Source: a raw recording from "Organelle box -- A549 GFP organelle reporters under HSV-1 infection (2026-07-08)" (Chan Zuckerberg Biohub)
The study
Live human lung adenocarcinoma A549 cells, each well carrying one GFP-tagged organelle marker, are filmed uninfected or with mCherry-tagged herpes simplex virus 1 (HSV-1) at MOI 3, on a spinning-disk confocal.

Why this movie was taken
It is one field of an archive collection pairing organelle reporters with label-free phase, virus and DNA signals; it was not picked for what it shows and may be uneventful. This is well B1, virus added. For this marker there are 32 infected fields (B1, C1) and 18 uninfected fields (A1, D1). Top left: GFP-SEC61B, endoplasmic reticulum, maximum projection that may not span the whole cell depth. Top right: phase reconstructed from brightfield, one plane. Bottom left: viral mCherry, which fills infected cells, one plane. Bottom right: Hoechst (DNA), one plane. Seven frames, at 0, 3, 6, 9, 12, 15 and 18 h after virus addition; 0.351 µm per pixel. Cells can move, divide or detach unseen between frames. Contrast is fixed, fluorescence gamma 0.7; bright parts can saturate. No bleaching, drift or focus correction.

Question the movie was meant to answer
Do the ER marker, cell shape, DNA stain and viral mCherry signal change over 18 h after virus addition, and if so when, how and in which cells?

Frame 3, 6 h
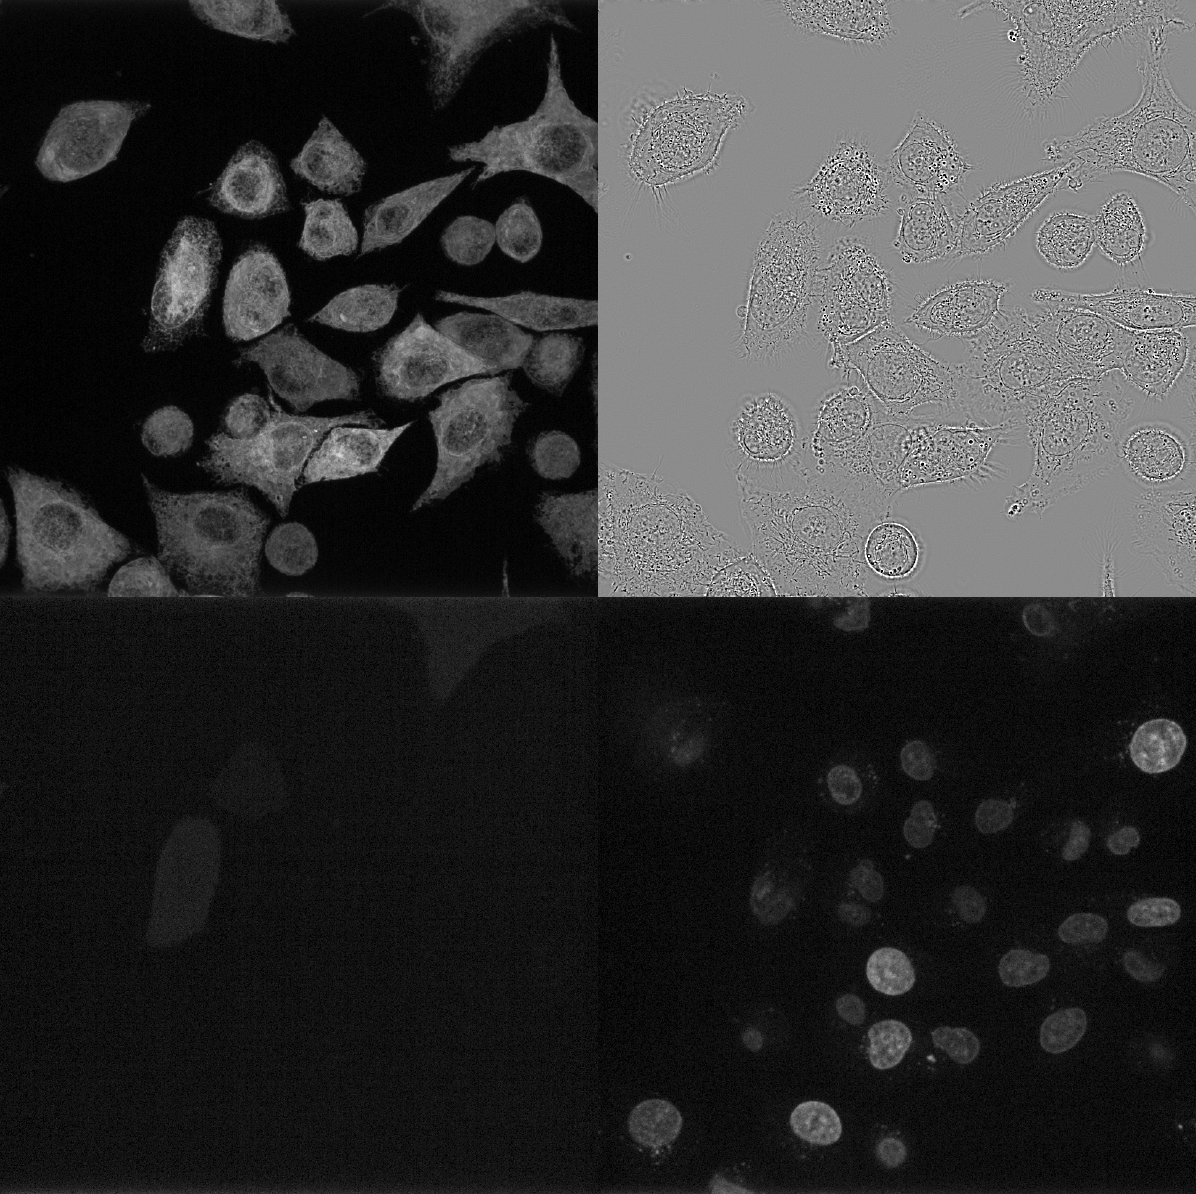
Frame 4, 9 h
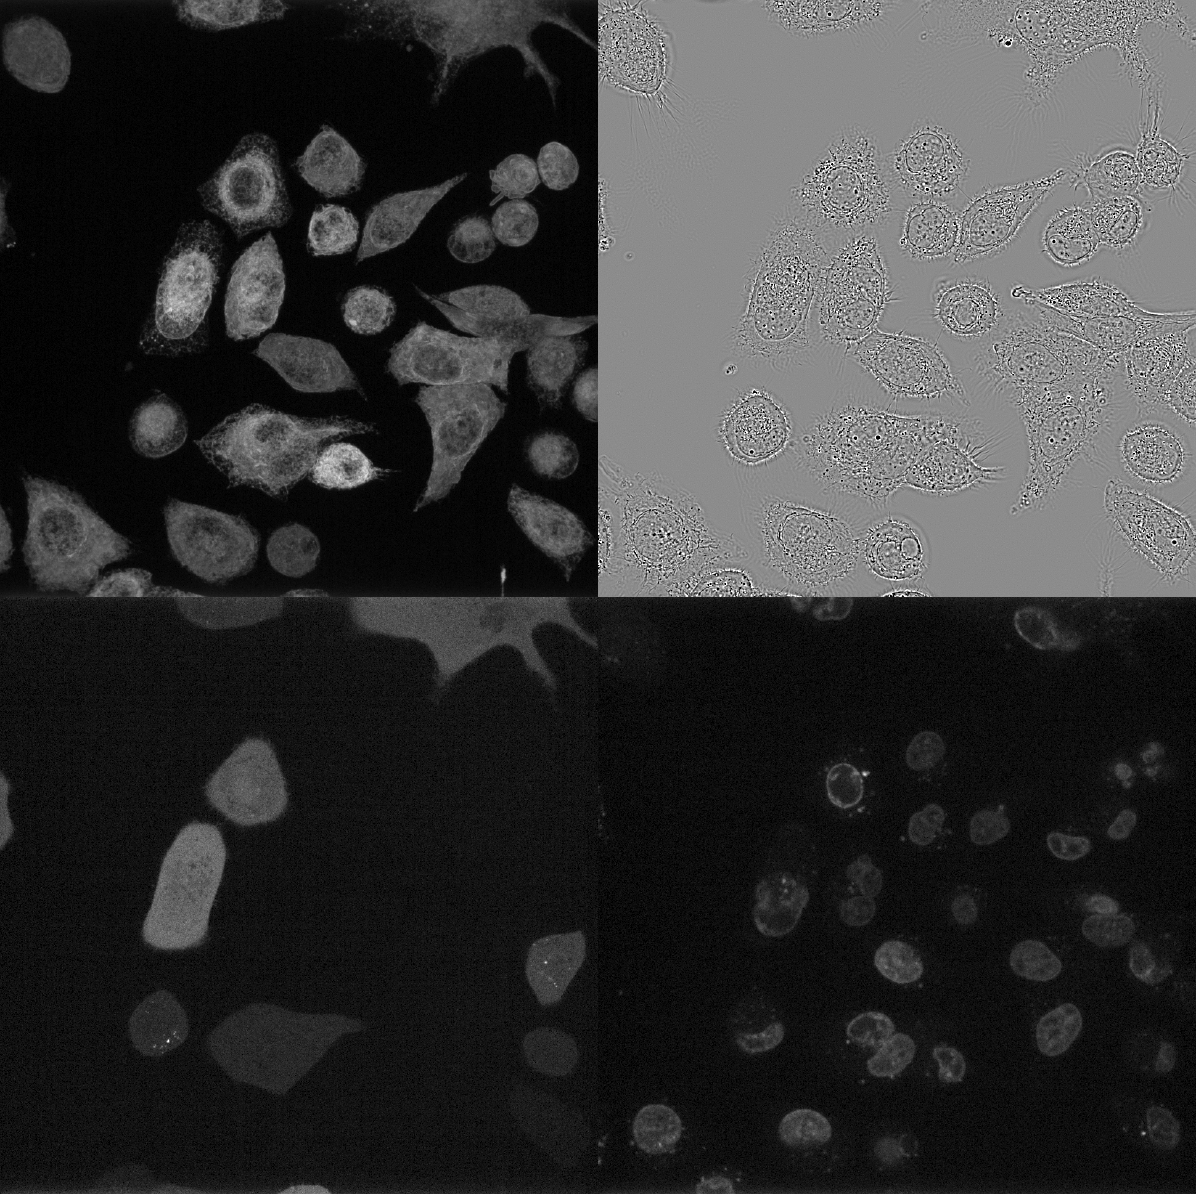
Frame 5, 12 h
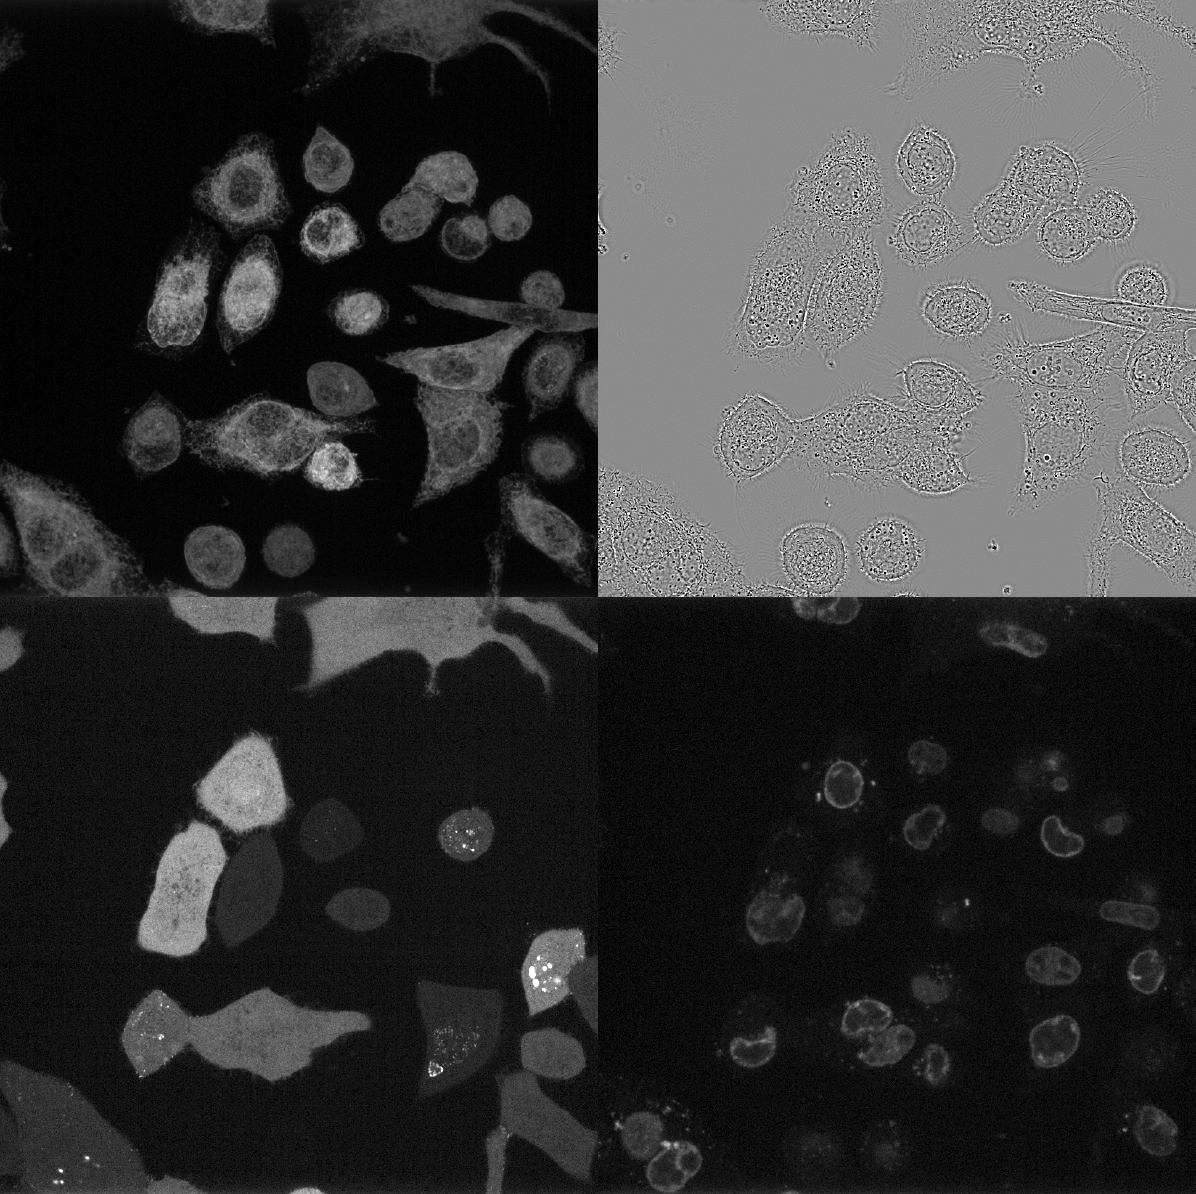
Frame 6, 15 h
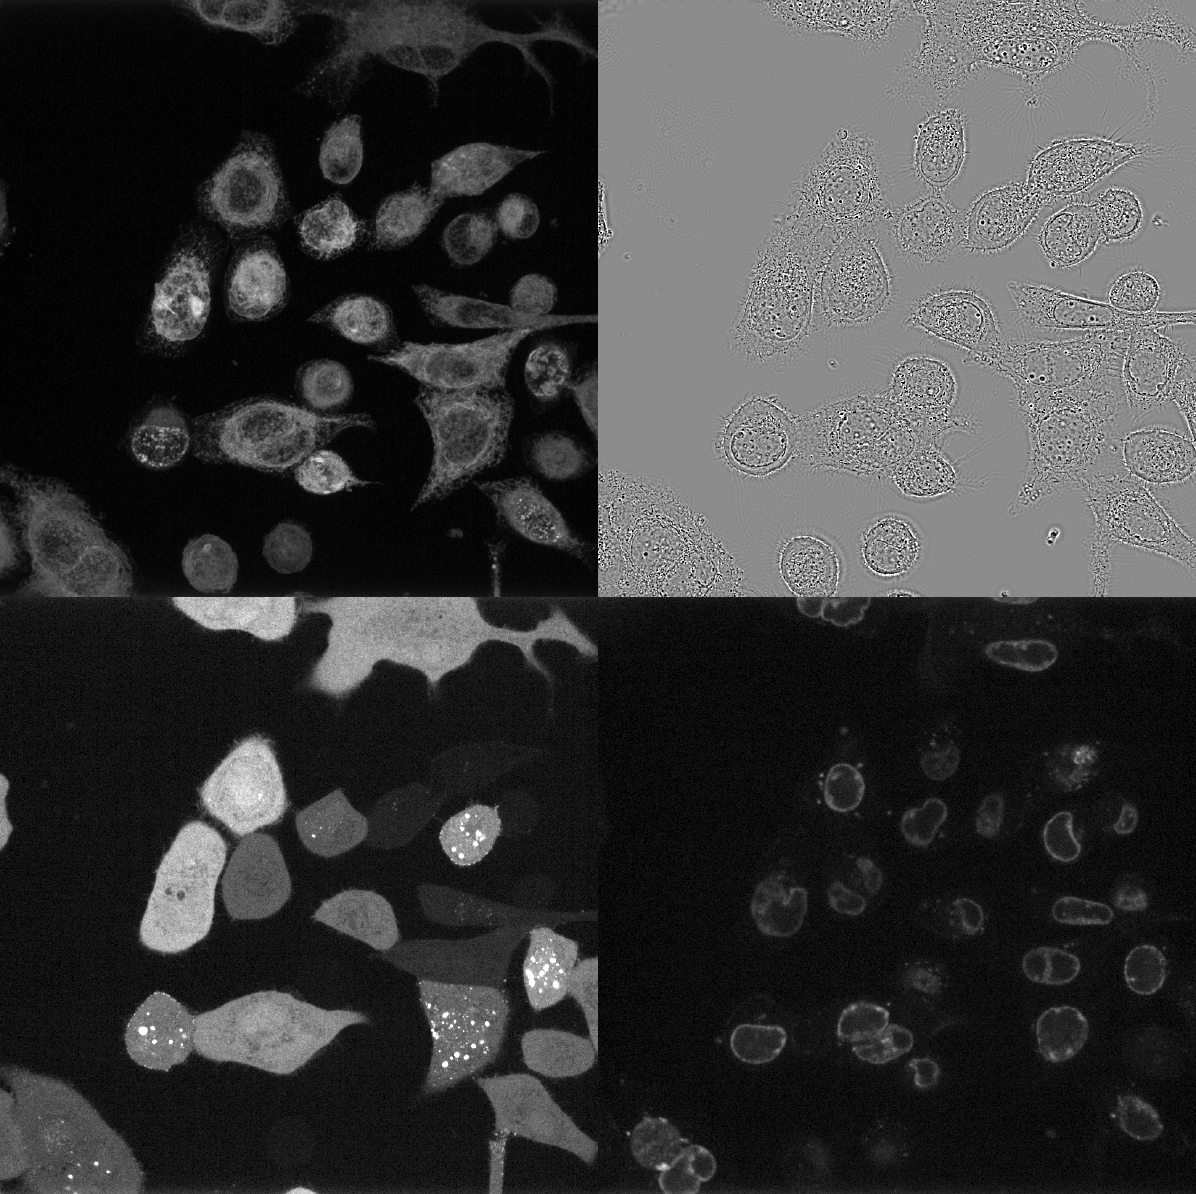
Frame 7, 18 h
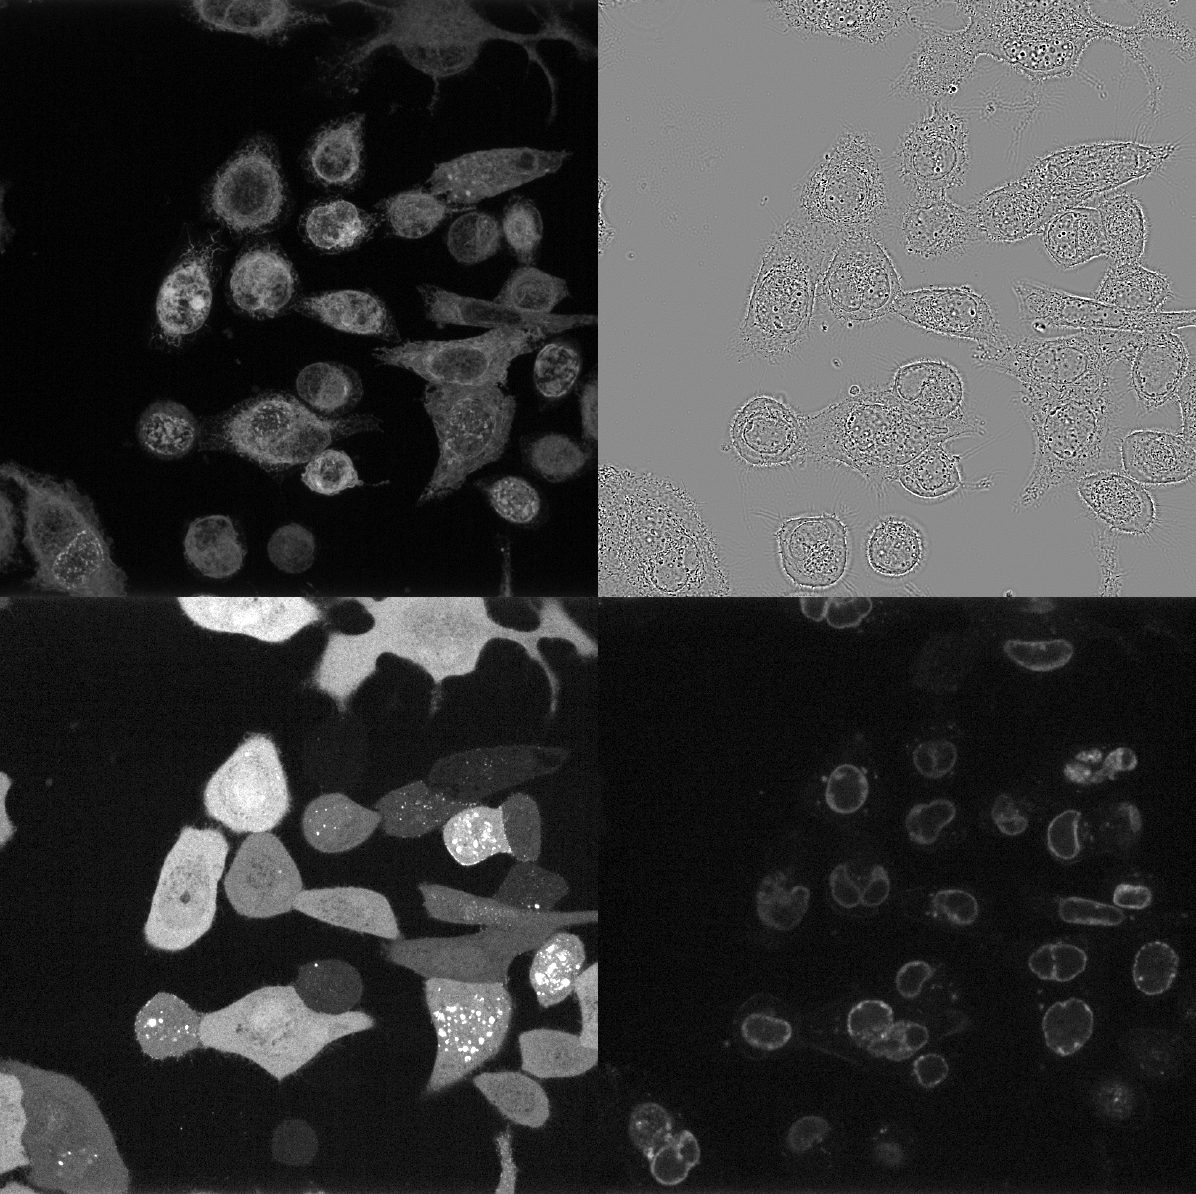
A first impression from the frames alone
Late SEC61B clumps concentrate over the nuclear interior, inside the ring of displaced chromatin. Seen: at 15 h most granular SEC61B in the round lower-left cell and nearly all bright ER in the right-edge cell projects inside the Hoechst ring. The clumps do not match mCherry puncta, so bleed-through is unlikely. Inference: invaginated or multilayered nuclear envelope, ER packed above the nucleus, or SEC61B entering an altered inner nuclear membrane could all give this. A translocon marker at nuclear-envelope infoldings would extend the usual view of egress remodelling, but maximum projection cannot separate these options. Similar granules occur in another infected well and not in the uninfected fields examined.

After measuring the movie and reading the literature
ER marker clumps over herpes-infected nuclei
At 18 hours after herpes simplex virus was added, 11 of 61 measured nuclei in three infected fields, and 0 of 82 in three uninfected fields, had an endoplasmic reticulum protein gathered into bright grains or strands within the outline of the nucleus as seen from above; whether the grains lie inside, on or just above the nucleus is unknown.

What cannot be tested comes first. The GFP panel is a maximum projection, Hoechst is one plane, and there is no lamin or second ER marker. These files therefore cannot show whether the grains are inside the nucleus, in its envelope, or on its faces. The projection could place ER lying above or below the nucleus inside the chromatin ring. It does not by itself readily explain why texture stops at the nuclear outline.

What is seen: at 18 h, 11 of 61 measured infected nuclei had SEC61B grains or strands concentrated within the Hoechst outline, against 0 of 82 uninfected nuclei. At 15 h it was 3 of 60, all in the main movie. Before that none of 302 passed, although the right-edge cell shows faint grains by eye at 12 h. The cut-off was set after viewing; other cut-offs give 7 to 16 of 61 and still 0 of 82. All come from two infected wells of one experiment.

In the round lower-left cell, fine structure is roughly tenfold stronger inside the outline than just outside at 15 h, and the adjoining ER is smooth. Sliding the nuclear mask gave the best contrast within 2 pixels per axis of the true outline in 14 of 14 granular observations, though selection makes this partly circular. Viral mCherry does not explain the grains, and nothing is saturated. Of the reader's four cells, two are clear, one is weak, and one is clumpy throughout the cell.

Evidence on mechanism is mixed. The SEC61B rim lies deeper within the outline than in other infected nuclei (p=0.022), but its distance from the chromatin peak does not differ (p=0.079). In two pairs of neighbouring nuclei one was two to four times more granular, but the neighbours were not smooth and the cells may overlap or be fused. Granularity follows chromatin margination only weakly.

I infer remodelling at the nuclear envelope as most likely (about 55%), with ER packed over the nucleus next (about 25%). Entry into the inner membrane and reporter clumping or dying cells remain possible.

The record has no paper. The nearest result opened is a review describing ER compression around the envelope in HSV-1; the primary paper, Maeda 2017, could not be opened. Envelope folds, puncta and infoldings are also known in related settings, and calnexin's envelope ratio was unchanged in one study. What is left as new is the grainy SEC61B pattern within the nuclear outline in a minority of these cells. The archive's own GFP stacks could settle its depth.

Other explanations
1. ER outside the nucleus packed or fragmented on its upper or lower face: about 25%. For: HSV-1 compresses ER around the envelope (review); core/ring GFP is median 1.86 in granular nuclei; a projection would place such ER inside the ring. Against: sharp stop at the outline beside smooth ER; unequal neighbours.

2. SEC61B diffusing into an altered inner nuclear membrane, or detached intranuclear membrane: about 12%. For: deeper rim. Against: the same shift follows if flanking cytoplasmic ER is lost; not resolvable.

3. ER fragmentation of dying or rounding cells, or clumping of the GFP reporter: about 7%. For: several granular cells are round; some uninfected nuclei or bodies pass one criterion (Gc up to 1.27 in A_1_6). Against: spread infected cells show it; 0/533 uninfected nuclei pass both. Matched dying controls were not available.

4. Bleed-through, saturation or noise: under 1%.

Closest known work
Nearest opened:
- PMC8146395 (opened): review citing Maeda 2017, HSV-1 compresses ER around the nuclear envelope; a UL34-null mutant disperses it. Same: ER gathers at the nucleus. Left as new: discrete SEC61B grains confined to the nuclear outline in a minority of cells. Maeda 2017 (PMC5446647) could not be opened and may already show this.
Others:
- PMC6107581 (opened): CHMP4B puncta at the rim, not associated with calnexin; inner-membrane invaginations on CHMP4 depletion. Differs: depletion needed, not an ER marker.
- PMC6406291 (opened): VAPB NE:ER ratio 1.18 to 1.80 at 16 h, calnexin unchanged. Differs: rim staining, no grains described in passages read. The calnexin result does not support general ER enrichment.
- PMC4306828, PMC6681629 (opened): nuclear-membrane folds by EM in Us3-deleted HSV-1. Differs: mutant, no ER marker.
- PMC9262197 (opened): soft X-ray tomography; cites ER condensation at the rim.
- PMC12548478 (opened): KSHV nucleoplasmic reticulum; cites lamin-positive protrusions in HSV-1.
- PMC4664973 (opened): HCMV inner-membrane infoldings.
- PMC4181793 (abstract only): refers to herpesvirus-induced envelope invaginations.

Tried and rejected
- Corrected: I earlier used the SEC61B-to-Hoechst peak offset against uninfected nuclei as evidence. Uninfected nuclei often lack a chromatin ring, so that offset is confounded; against other infected nuclei at 18 h it is not significant (p=0.079).
- Corrected: neighbouring nuclei are less granular, not free of grains.
- Corrected: an earlier statement that mCherry correlation never exceeded 0.11 was wrong for raw intensity (0.25 in one C_1_0 nucleus); top-hat correlation is 0.00 there.
- Per-field median granularity barely separates conditions: infected Gc 0.47-0.51 against uninfected 0.34-0.39 at 18 h; the effect is in a minority of nuclei.
- Radial distribution cannot tell surface from interior.
- Correlation with margination 0.26 and with mCherry level 0.39: weak.
- The large C_1_0 nucleus did not segment (merged 20,508 px) and was measured by hand-placed discs.

